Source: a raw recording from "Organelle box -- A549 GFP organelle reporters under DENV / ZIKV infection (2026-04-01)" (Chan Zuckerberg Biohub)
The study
Live human lung adenocarcinoma cells (A549), each well carrying one GFP-tagged organelle marker (SEC61B, TOMM20, EEA1 or CLTA), were imaged in 3D every 6 h, uninfected or after adding Dengue or Zika virus, with two replicate wells for each.

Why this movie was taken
It is one of 17 Dengue fields with the EEA1 marker (wells C3 and C4; this one is C3), in a collection that also has 17 Zika and 16 uninfected fields for comparison. It was not chosen for what it shows. Left: EEA1-GFP, marking early endosomes, as the archive's maximum projection, which may not span the whole cell depth (gamma 0.7; brightest parts can saturate). Right: label-free phase reconstructed from brightfield, one plane. Four frames at 0, 6, 12 and 18 h after the first; filming began a few hours after virus was added, exact delay and dose not given. Scale 0.352 µm per pixel. No channel shows which cells are infected. Cells can move, divide or detach unseen between frames; bleaching, drift and focus are uncorrected.

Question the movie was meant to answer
In a well given Dengue virus, do the number, brightness or distribution of EEA1-labelled endosomes, or the cells' shape and number, change over 18 h, and if so, does this differ from uninfected wells?

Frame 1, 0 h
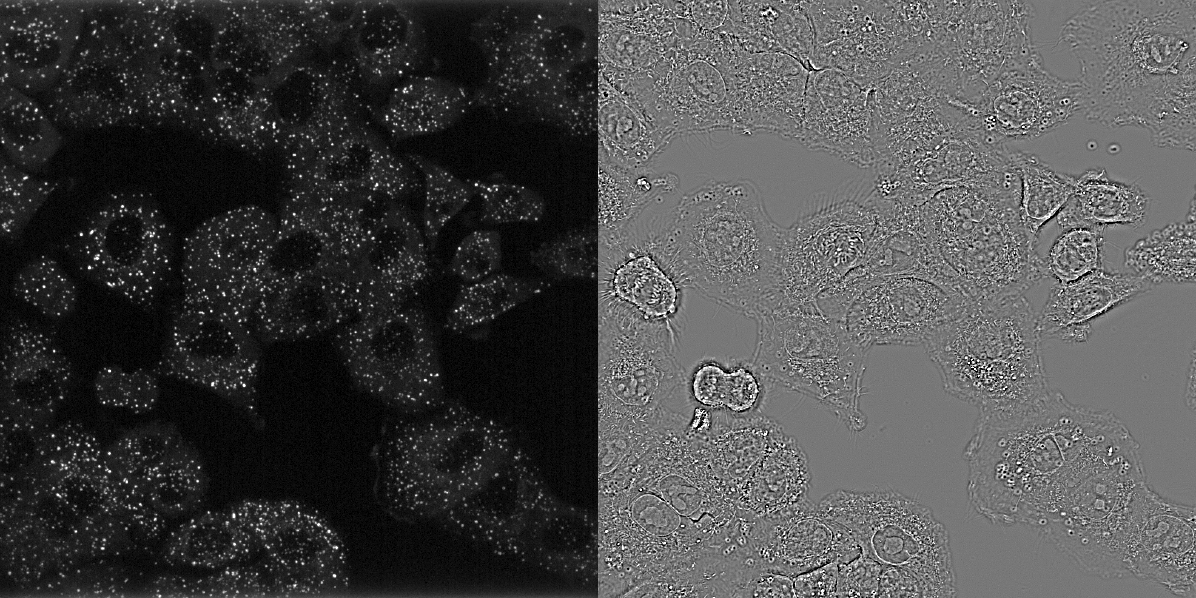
These A549 lung epithelial cells are running a busy endocytic system, and EEA1 marks its first sorting station. EEA1 is a long tether that cycles between cytosol and membrane, docking where active Rab5 and the lipid PI3P coincide and drawing incoming vesicles together so they fuse. Both pools are visible here: discrete puncta, scattered through each cytoplasm and absent from most of the nuclear area, over a faint diffuse haze that is probably unbound EEA1-GFP. Other work shows that dengue usually enters by clathrin-mediated endocytosis, passes through Rab5-positive early endosomes and fuses its envelope in acidified, often later, compartments. Since virus was added hours ago, much of the initial entry has probably passed, so later changes could reflect replication, stress or ordinary growth.

The population looks healthy and proliferative. Most cells are flat and spread in islands with open substrate between them. One pinched, two-lobed cell appears to be in cytokinesis, with endosomes in both halves, and a nearby rounded cell anchored by fine fibres may be entering or leaving mitosis, or detaching. Endosomes already vary: one cell has larger, brighter puncta ringing its nucleus, while neighbours carry finer, dispersed ones. That cannot be assigned to infection, and this frame serves as the baseline.

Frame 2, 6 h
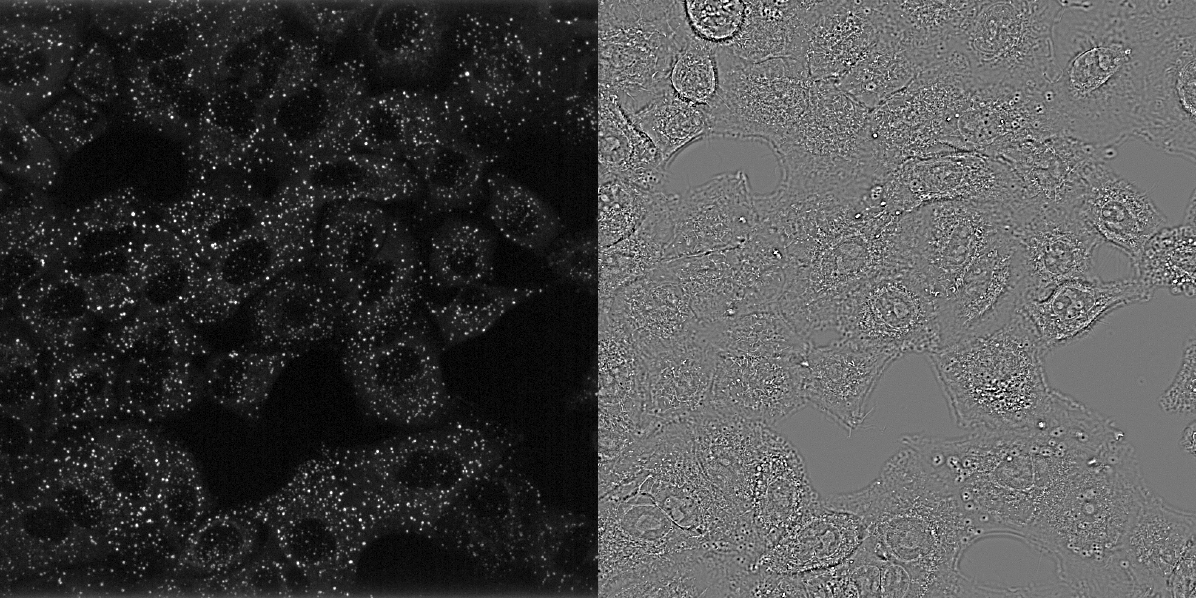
The A549 cells spent these six hours growing and spreading into free substrate, and their early endosomes spread with them. The large gap left of centre is now mostly filled by flat, touching cells, and the two lower islands have joined. Migration and spreading probably did most of this, with some help from division. The pinched, two-lobed cell and its rounded neighbour are gone, with flat cells in their places. That fits completed cytokinesis and respreading, though six hours is too long to trace daughters or exclude detachment. New rounded cells near the upper edge may be in mitosis.

EEA1 still marks many separate puncta around dark nuclei, so Rab5- and PI3P-dependent docking probably continues. There is no field-wide clustering or loss of endosomes. The haze looks slightly fainter in places, which thinner, flatter cells or bleaching could explain. Nothing here points to dengue injury, but early replication could be under way without altering EEA1 or cell shape.

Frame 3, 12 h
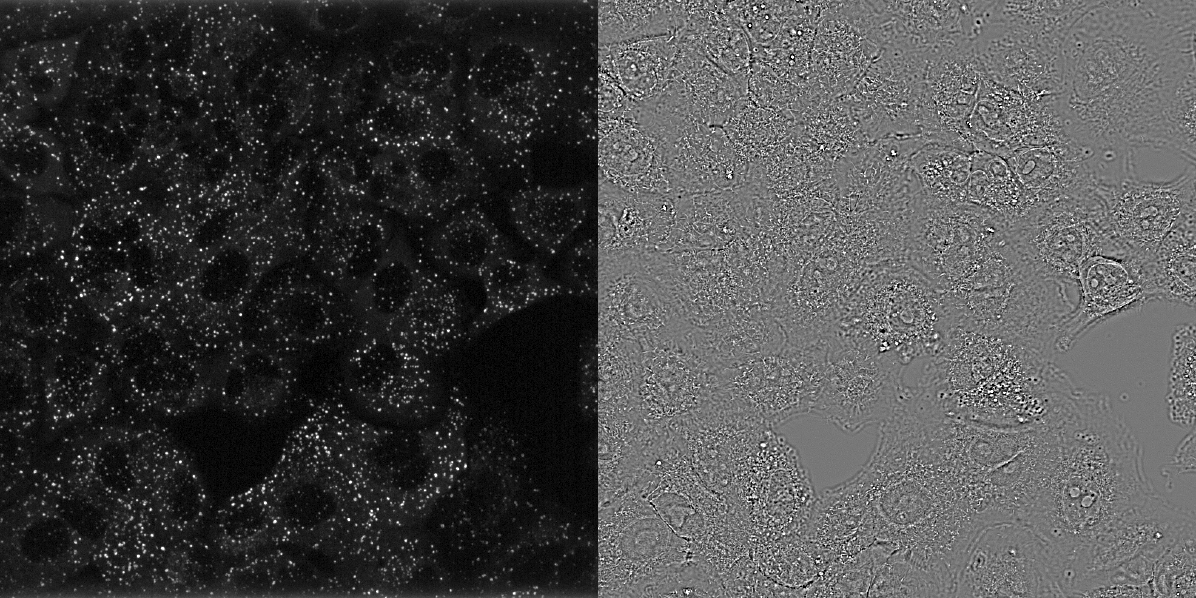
The A549 cells kept closing their sheet, and early endosomes remained dispersed. Cells have covered the upper-left gap and the small lower one, and have narrowed the central gap to about a third of its former area; the larger right-hand gap stays open but has also shrunk. Where the central gap has closed, phase shows flat cytoplasm but EEA1 puncta are sparse. This fits a thin, probably actin-driven lamella with few endosomes, which mostly sit in the thicker cytoplasm around the nucleus. The rounded cells at the upper edge are gone and flat cells occupy the area, compatible with mitotic exit, though detachment or movement is possible.

EEA1 puncta are about as dense and as bright across the sheet as at 6 h, so early endosome tethering probably continues while cells spread. Individual cells still differ. The brightest group, beside the central gap, is not new: it lies where the two lower islands met by 6 h, and its puncta were already bright then. One of its nuclei carries a sharp crease that can be followed back to 0 h, when this cell and its apparent partner sat in separate islands, so they are probably neighbours that met.

A few cells show coarse granules in phase, perhaps lysosomes, lipid droplets or vacuoles. One has been granular since 0 h, while another above it has coarsened since 6 h and has dimmer puncta. This is not specific evidence of dengue, and there is no widespread rounding or loss.

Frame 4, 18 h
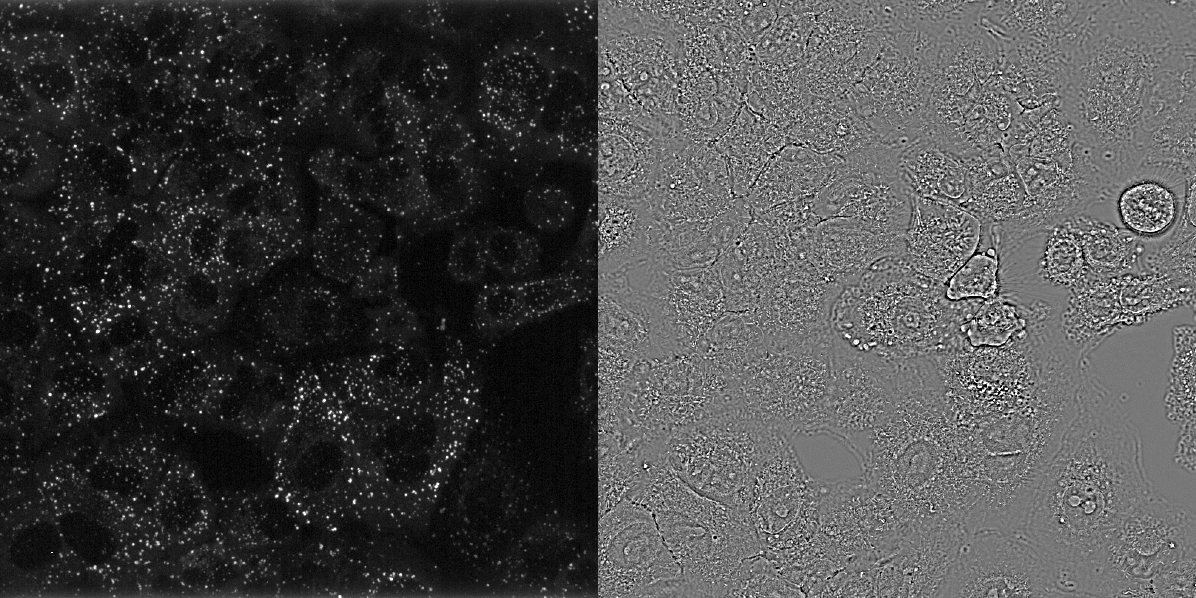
The A549 sheet is still filling in, but a group of cells toward the right has pulled back and rounded. Thin lamellae have narrowed the central gap, and EEA1 puncta remain sparse in this new margin. Toward the right, a spherical cell has appeared, near two compact, high-contrast cells with irregular edges. Between these compact cells and their neighbours, a space that held cytoplasm and EEA1 puncta at 12 h has lost its signal down to the level of bare substrate. Fine fibres radiate across it from a compact cell, probably retraction fibres left on the substrate. Mitosis, recent division, crowding or early death could explain the rounding; the cells keep puncta, so they have not lost all endosomes.

EEA1 endosomes differ between cells. Dimmer and fewer puncta are concentrated in this contracting group, where taller cells partly outside the imaged depth could also lower the signal. The bright group beside the central gap carries slightly fewer puncta than before, the brightest of them brighter still and many near its edges. More homotypic fusion or clustering could do this, but they are not measurably wider at this resolution. The coarse-granuled cell nearby has only faint puncta, so its granules are probably not early endosomes.

There is no field-wide collapse. In other A549 work, dengue-induced death became prominent only about 48 h after infection (PMC3817122). Rounded and compact cells also appear in uninfected wells, so this local contraction cannot be assigned to virus without infection labelling.

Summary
EEA1 tethers incoming vesicles on early endosomes where active Rab5 and PI3P coincide, helping them fuse and feed cargo toward recycling or degradation. At 0 h, these A549 cells held many separate EEA1 puncta around dark nuclei, over a faint, probably cytosolic haze. Cells formed islands, and one pinched pair was probably finishing cytokinesis. By 6 h, cells had filled much of the open substrate and joined islands by spreading and migrating, probably with some division. By 12 h, they had closed the upper-left gap, and thin lamellae with few endosomes were narrowing the central one; puncta stayed about as dense and bright as before. By 18 h, the central gap was nearly closed, while a group toward the right had pulled back, leaving a vacated space crossed by fine fibres, with one spherical and two compact, high-contrast cells. Puncta there were fewer and dimmer. Early endosomes persisted throughout, and bright puncta stood out beside the central gap from 6 h onward. The sheet grew without general collapse.

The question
This movie answers partly. Cell cover rises from about 83 to 98% of the field, and cell number probably rises too, although migration across the field edge prevents a firm count. Most cells stay flat, with local rounding and retraction toward the right at 18 h. EEA1 puncta stay dispersed. Their density over covered area is steady from 0 to 12 h (about 6 per 100 square µm) and lower at 18 h (5.3), when dimming is concentrated in the retracting group.

Three uninfected fields from two wells instead rise from 5.1–5.7 to 6.3–6.7, and two other Dengue fields change little. The uninfected fields began sparser, however, and at matched cover of about 91–93% both kinds of field hold about 6.3–6.4. Crowding could therefore account for the difference, and no uninfected field reached the cover at which this one declined. Puncta did not dim in the uninfected fields, which argues against bleaching as the main cause here; focus and cell height remain possible. Uninfected wells also contain rounded, compact and granular cells. No clear dengue effect is shown, and a small or late one is not excluded by so few fields without an infection label.

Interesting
1. The bright EEA1 group beside the central gap probably comes from neighbours that met, not sisters. A creased nucleus can be followed through all four frames, and at 0 h it lay in a different island from the other nucleus. From 6 to 18 h, the brightest tenth of its puncta gained about a quarter in brightness while puncta density fell by about a fifth; brightness elsewhere was nearly steady. Endosome fusion, clustering or reporter expression could explain this. The nuclear track is fairly secure, the cause uncertain. Test with a membrane label, Rab5 and PI3P probes, total GFP and dengue NS3 or E staining.

2. Coarse phase granules do not track EEA1. At 12 and 18 h, one granular cell has faint puncta, while another below it, granular since 0 h, has plentiful puncta. The granules may be lysosomes, lipid droplets or vacuoles; I am fairly confident that most are not early endosomes. Test with LysoTracker, a neutral-lipid dye and viral antigen staining.

3. Lamellae closing the central gap contain few EEA1 puncta, except that at 12 h the bright group had puncta right up to its edge. Early endosomes may be held nearer the nucleus by microtubule transport, or the thin margin may simply have little room. The pattern is moderately secure. Test with faster imaging, thickness-corrected puncta density and brief nocodazole treatment.

